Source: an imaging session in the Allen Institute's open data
# What a visual neuron hears when the mouse begins to stir

For most of nine and a half minutes, the synapses on these dendrites in mouse visual cortex rose and fell together. Almost any pattern on the screen set off a broad wave of input, and between waves they went quiet at once. Then the mouse shifted on its wheel. Within about three seconds the shared waves collapsed, and they never returned at their former strength.

Afterwards the dendrites received a smaller visual response that said more about the stimulus. The part common to all patterns had shrunk, while most tuned synapses kept their own preferences. Running then amplified those preferences. The collapse happened partway through a long series of identical stimuli, so this session offers an unusually clean view of brain state altering what a neuron is told.

## The system and the experiment

A cortical neuron collects thousands of excitatory synapses on its dendrites. Each can release glutamate when its axon fires, and each axon has its own preferences for the position, orientation and direction of a moving edge. From this mixture the neuron makes a far more selective output.

Here a fast microscope followed 131 sites of input, at about 200 samples per second, in a 15-week-old male mouse. The session records do not name the indicators, layer or cell type. The brief, local flashes look like those of a glutamate sensor, and slower transients in a second channel at the cell body look like calcium entry from spikes. I read them that way, and call the sites synapses, although some may blend more than one.

The cell-body plane held one cell body and 41 synapses on nearby dendrites. It was usable for only 14 minutes, mostly while the mouse was still. A second plane, the dendrite plane, held 90 synapses for nearly the whole 51-minute session. The two probably belong to one neuron, but their connection was not visible. Numbers refer to the dendrite plane unless stated otherwise, and response sizes are percentages of resting fluorescence.

The mouse watched drifting stripes, or gratings, shown for about a third of a second every 0.7 seconds. First came 16 directions in random order. Next, for 30 minutes, one grating was repeated about 2,400 times, with 40 each of four exceptions: a turn of 45°, a turn of 90°, a motionless grating and a blank. The 16 directions then returned, and small patches finally mapped where each synapse looked. Times count from the command to draw the grating and include an unmeasured screen delay.

## The inputs stop moving as one

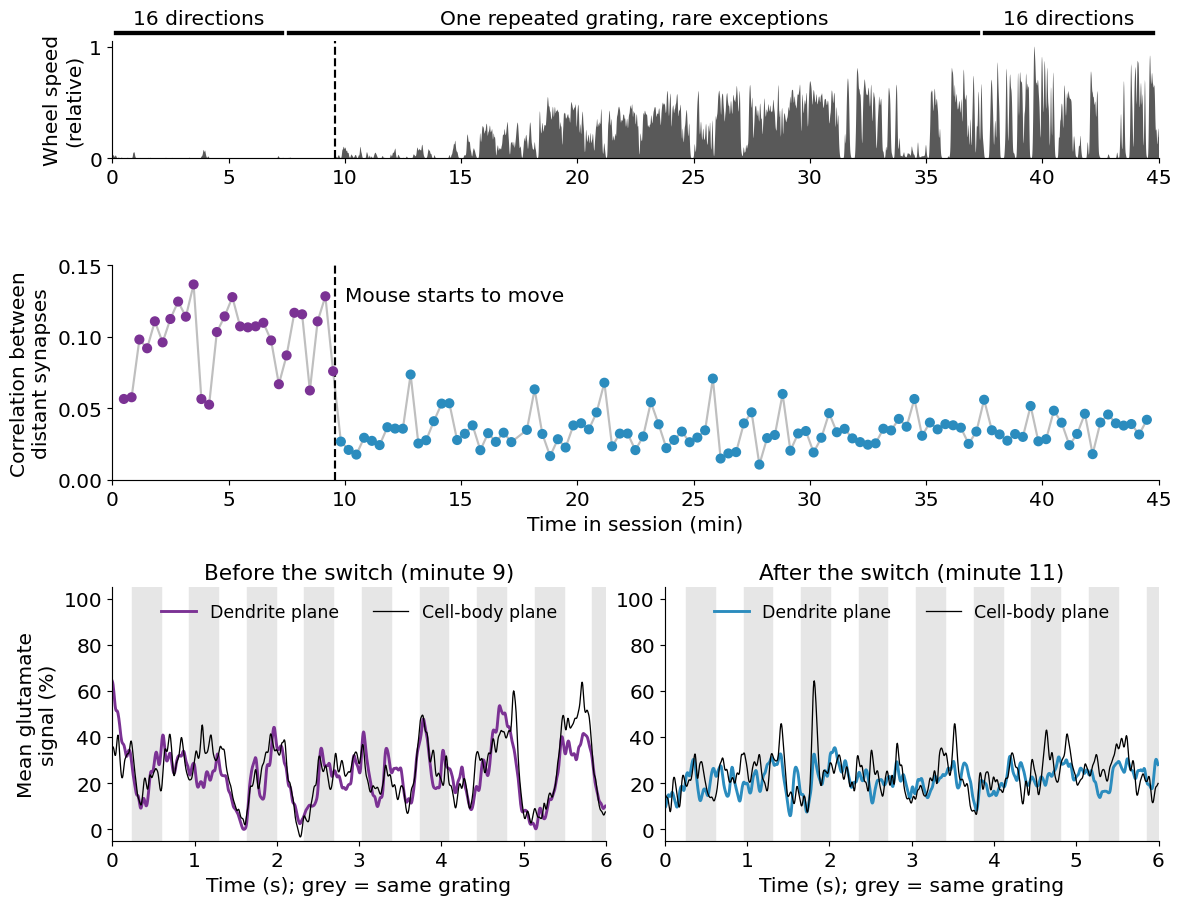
In the two minutes before the mouse stirred, distant synapses fluctuated together with an average correlation of 0.10, over and above their usual response to the grating. That is weak for any one pair, but it dominates a sum of many: the pooled inputs of the two planes correlated at 0.77. The lower left trace shows their shared waves and shared silences.

In the next two minutes the correlation between distant synapses was 0.025, and that between the planes 0.51. Slow power in the pooled input, from 0.5 to 4 cycles per second, fell by about four fifths, while fast fluctuations barely changed. The response to the unchanged grating dropped from 11.1% to 3.6%, about a fifth of the drop coming from a higher signal between gratings. It fell at 73 of the 90 synapses, and at 31 of the 41 in the cell-body plane.

Fatigue is a poor explanation. The first two minutes of repetition had left the response as large as it was among mixed directions, and the fall came within about 20 seconds of the movement. The sensor had not faded either, since resting brightness changed by only 2% across the switch. An earlier bout of movement, around the fourth minute, had briefly halved the correlation, although it trimmed the response only from 12% to 10%.

Nor did the new state require locomotion. It began with small fidgets, some six minutes before sustained running. When the mouse later stood still for more than ten seconds, the correlation recovered only to about 0.05. A motionless mouse could thus have two quite different cortical states, though the later pauses lasted little more than half a minute at most, and longer rest might have restored the waves.

Other work shows that quiet rodents have large, slow fluctuations in cortical voltage, which give way to smaller ones during activity (reviewed by Poulet and Crochet, 2019). Axons releasing noradrenaline and acetylcholine track such changes (Reimer and colleagues, 2016). The likely mechanism here is a rise in arousal that stopped the surrounding network from firing in collective bursts. That the mouse began the session drowsy is a guess, because its pupil was not measured.

## Stirring lowers the floor, and running raises the peak

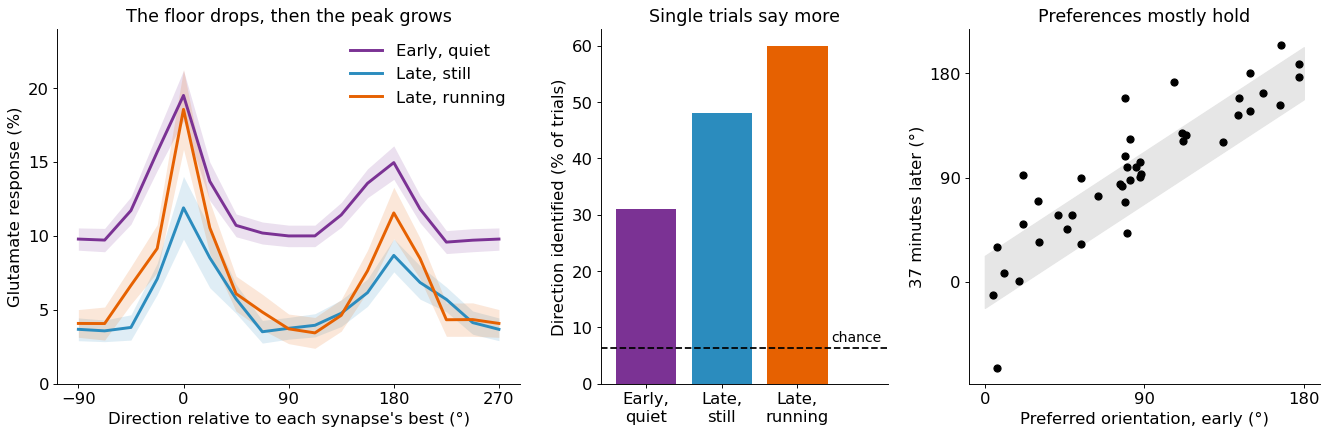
A synapse's response has two parts. The floor is what it gives to gratings at right angles to its favourite. The peak is the extra that its favourite direction adds. These parts changed separately.

In the early quiet state, the average synapse had a floor of 9.9% and a peak 9.6% above that. Half of its best response was therefore indiscriminate. Late in the session, with the mouse standing still, the floor was only 3.7%, while the peak, at 8.2%, was not reliably different. When the mouse ran, the floor stayed at 3.9% and the peak grew to 14.7%, about 1.8 times its size in neighbouring pauses.

Each step made the input more informative. Given equal numbers of examples, the pattern across the 90 synapses identified which of 16 directions had been shown on 31% of new trials in the quiet state, 48% in late stillness and 60% during running. Chance is about 6%. The number of synapses with a detectable direction preference rose from 49 early to 74 late.

Running did not treat all synapses alike. It raised the overall glutamate signal by about an eighth, from 20% to 23% of resting fluorescence, with reliable increases at 33 synapses and decreases at three. Relative to stillness, individual changes ranged from a 26% fall to a 78% rise, and they were moderately consistent between the repeated and the mixed gratings (correlation 0.51). Neighbours on a dendrite were not reliably alike in this respect. These individual changes also tracked shifts in resting brightness (correlation about 0.6), so movement of the tissue may contribute to them. The peak, however, grew from 9% to 14% even at the 38 synapses whose brightness held steady.

Running is known to strengthen visual responses in this part of cortex (Poulet and Crochet, 2019). Here that gain is already present in the arriving glutamate, before the neuron has integrated anything. My interpretation is that a grating in the quiet state triggers a collective burst, recruiting axons whatever their preference. Arousal removes the burst, and running strengthens the axons that the stimulus really suits. Some of the early floor, and of the shared waves, could also be glutamate spreading from nearby synapses on other cells. The early and late tuning curves lie 37 minutes apart, so the link between the lower floor and arousal rests on the rapid fall seen with the repeated grating.

## Preferences survive the change

The synapses largely kept their identities. Among the 42 that were tuned both early and late, preferred orientation moved by a median of 15°, against 45° for randomly paired synapses. Twenty-nine stayed within 22.5°, the grey band in the figure above, and only four moved by more than 45°. Half an hour of one repeated grating did not detectably attract preferences towards it or push them away.

The change was nevertheless larger than the 6° to 7° by which preferences varied within either period, and part of it was shared. Thirty of the 42 synapses turned the same way, and the median rotation across the group was 9° (plausible range 5° to 14°). Separate axons have little reason to retune in step. A slight roll of the eye as the mouse became active would have this effect, although that is only a guess. The stable remainder is what one expects if each synapse inherits its preference from a presynaptic cell whose own tuning holds.

## A few synapses point to the cell's choice

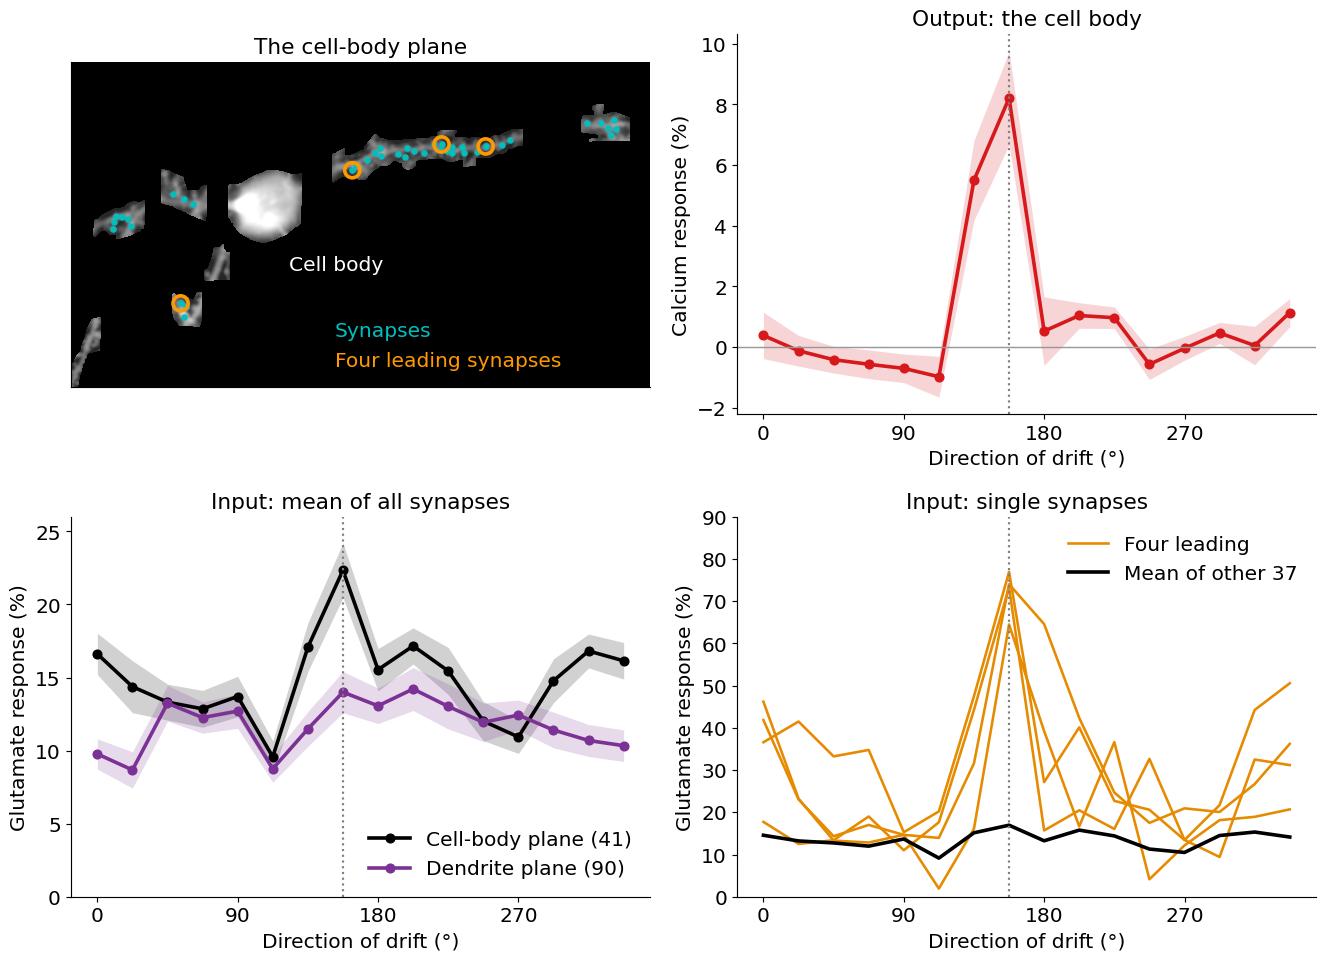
In the early quiet period, the cell body was sharply selective. It gave a calcium transient on 58% of presentations of one direction, 157.5°, and on 30% at the neighbouring 135°. Across the other 14 directions the rate was 4%, no more than noise would produce. The same stripes drifting the opposite way did almost nothing.

The 41 nearby synapses, taken together, favoured exactly the same direction, and their pooled tuning curve correlated with the cell body's at 0.80. But they were much less choosy. They gave 22% for the best direction, 16% for its opposite and 14% on average for all the others. An input advantage of about one and a half times became a nearly all-or-none output.

That advantage was concentrated. Four synapses, a tenth of the sample, supplied about half of it, even on trials that played no part in picking them out. They lay on two different stretches of dendrite and fluctuated largely independently, with correlations from 0.01 to 0.22. They probably represent separate axons that agree about direction. The 90 synapses of the dendrite plane showed no reliable match to the cell body (correlation 0.33), although they responded to the same part of the screen.

Could the cell's own firing have leaked into the input signal? The input advantage was absent on the eight best-direction trials with the weakest calcium signals, which fits either leakage or a real cause. Timing argues against leakage: the extra glutamate reached half its height at 160 milliseconds, and the calcium not until 380.

A spike threshold is the usual way to turn a small input advantage into a large output difference. Yet a threshold on these 41 synapses alone would not work. On 98 trials of other directions their pooled signal exceeded its median for the best direction, and the cell body gave a transient on only 7% of them. Which synapses are active must matter, or else unseen excitation and inhibition settle the outcome. Glutamate signals show release, and do not reveal how strongly each synapse moves the cell's voltage.

## A rare orientation arrives early and strong

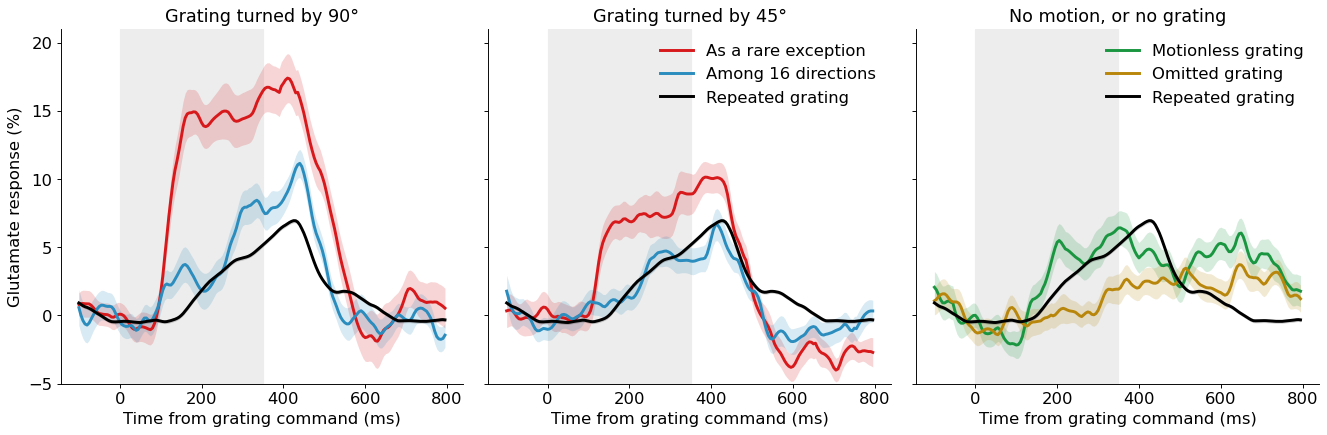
After the switch, the repeated grating produced a slow ramp of input averaging 3.7%. A rare grating turned by 90° produced 14.7%. The identical turned grating gave only 5.5% when it appeared later among the 16 directions. As an exception it therefore drew about 2.7 times the input (plausible range 1.9 to 4.1). Forty of the 90 synapses responded reliably more to the exception, and two less. The enhancement held during running (17.9% against 7.4%) and outside it (9.0% against 3.4%). This comparison came after all the exceptions, so elapsed time may contribute. Among the opening 16 directions, in the more responsive quiet state, the same grating gave 9.7%.

The timing was as striking as the size. The exception drove the input to half its height by 130 milliseconds, whereas the repeated grating took 265, and the turned grating about 280 among mixed directions, early or late. The responses to the turned grating in its two contexts had separated by 120 milliseconds, within about 20 milliseconds of the first visible rise. Much the same synapses led in both contexts (correlation 0.82), but the boost was not confined to them. The third that responded best to that grating gained about 12 percentage points, and the third that normally ignored it still gained 4 to 5.

Electrical recordings in mouse visual cortex have found early adaptation in the input layer, followed by an enhanced response to oddities in the upper layers about 100 milliseconds or more later (Gallimore and colleagues, 2023, preprint). The enhancement here shows no such wait. This suggests that the pathway was already primed before the exception appeared. Axons tuned to the rare orientation may have been rested, whereas mixed directions kept them partly tired. Yet longer rest brought no larger response: the eight exceptions that came within 11 seconds of the previous one gave 16%, and the 13 that came after more than 40 seconds gave 13%. Any fatigue would have to build over many presentations. A standing bias imposed by feedback from other areas would also fit, and this session cannot separate the two.

The other exceptions argue against a general alarm signal. The 45° turn initially gave 11.4%, but only 3.1% after the twenty-third minute, no more than it later gave among mixed directions. The 90° response held up over the same span, at 15.9% and then 14.0%. Adaptation spreading slowly to similar orientations is one guess, but the response to the repeated grating itself barely faded, and a shift of gaze cannot be excluded. A motionless grating gave about the same response as the repeated one, followed by a modest late tail. A blank produced no burst at the expected time, only a slow rise of 2% to 3%. These dendrites received strong news of a very different orientation, and little news of a missing one.

## The inputs share a view, but neighbours hardly share a preference

Most synapses looked at the same place. Seventy-seven of the 90 were excited from a restricted region of the screen, and 61 of those had their best position within 15° of a common centre. Four lay more than 25° away. The pooled maps of the two planes agreed closely (correlation 0.87). Three quarters of the best positions sat at the edge of the mapped area, and any spreading glutamate would make the maps more alike, so the true scatter is probably larger. Agreement of this kind is expected when a neuron draws most of its input from one part of the cortical map of space.

Direction preference showed almost no order along the dendrites. Synapses closer than about an eighth of the cell body's width, probably around two micrometres, had slightly similar tuning curves (correlation 0.13) and shared moment-to-moment fluctuations (0.18) after the switch. At up to twice that distance, the values were 0.06 and 0.07. Beyond half a cell body's width, tuning similarity was zero and shared fluctuation was a flat 0.035. Over such short distances, blur or spreading glutamate could produce all the extra similarity. Earlier work in mice likewise finds little local clustering by orientation (summarised by Kirchner and Gjorgjieva, 2021).

One pair broke the rule. In the quiet period, exactly one synapse in each plane was reliably suppressed by gratings, its signal falling by about half or more. These two were also the most strongly correlated of all 3,690 pairs spanning the planes, at 0.37 against a typical 0.09, and they stayed as tightly linked after the switch. My guess is that one axon, from a cell silenced by contrast, touched the dendrites twice. In glimpses after the first half hour, however, the synapse in the cell-body plane was faint and no longer suppressed, perhaps because it had slipped out of focus.

## What this neuron suggests

This is one mouse, probably one neuron, a small fraction of its synapses and a single lasting change of state. Within those limits, the dendrites received a fairly fixed set of preferences whose strength depended heavily on circumstances. Stirring removed much of what the inputs had in common, running enlarged what distinguished them, and one orientation drove them harder and earlier when it was rare. The cell body was lost from view for most of the active period, so whether the neuron turned its clearer input into a clearer output remains unknown.

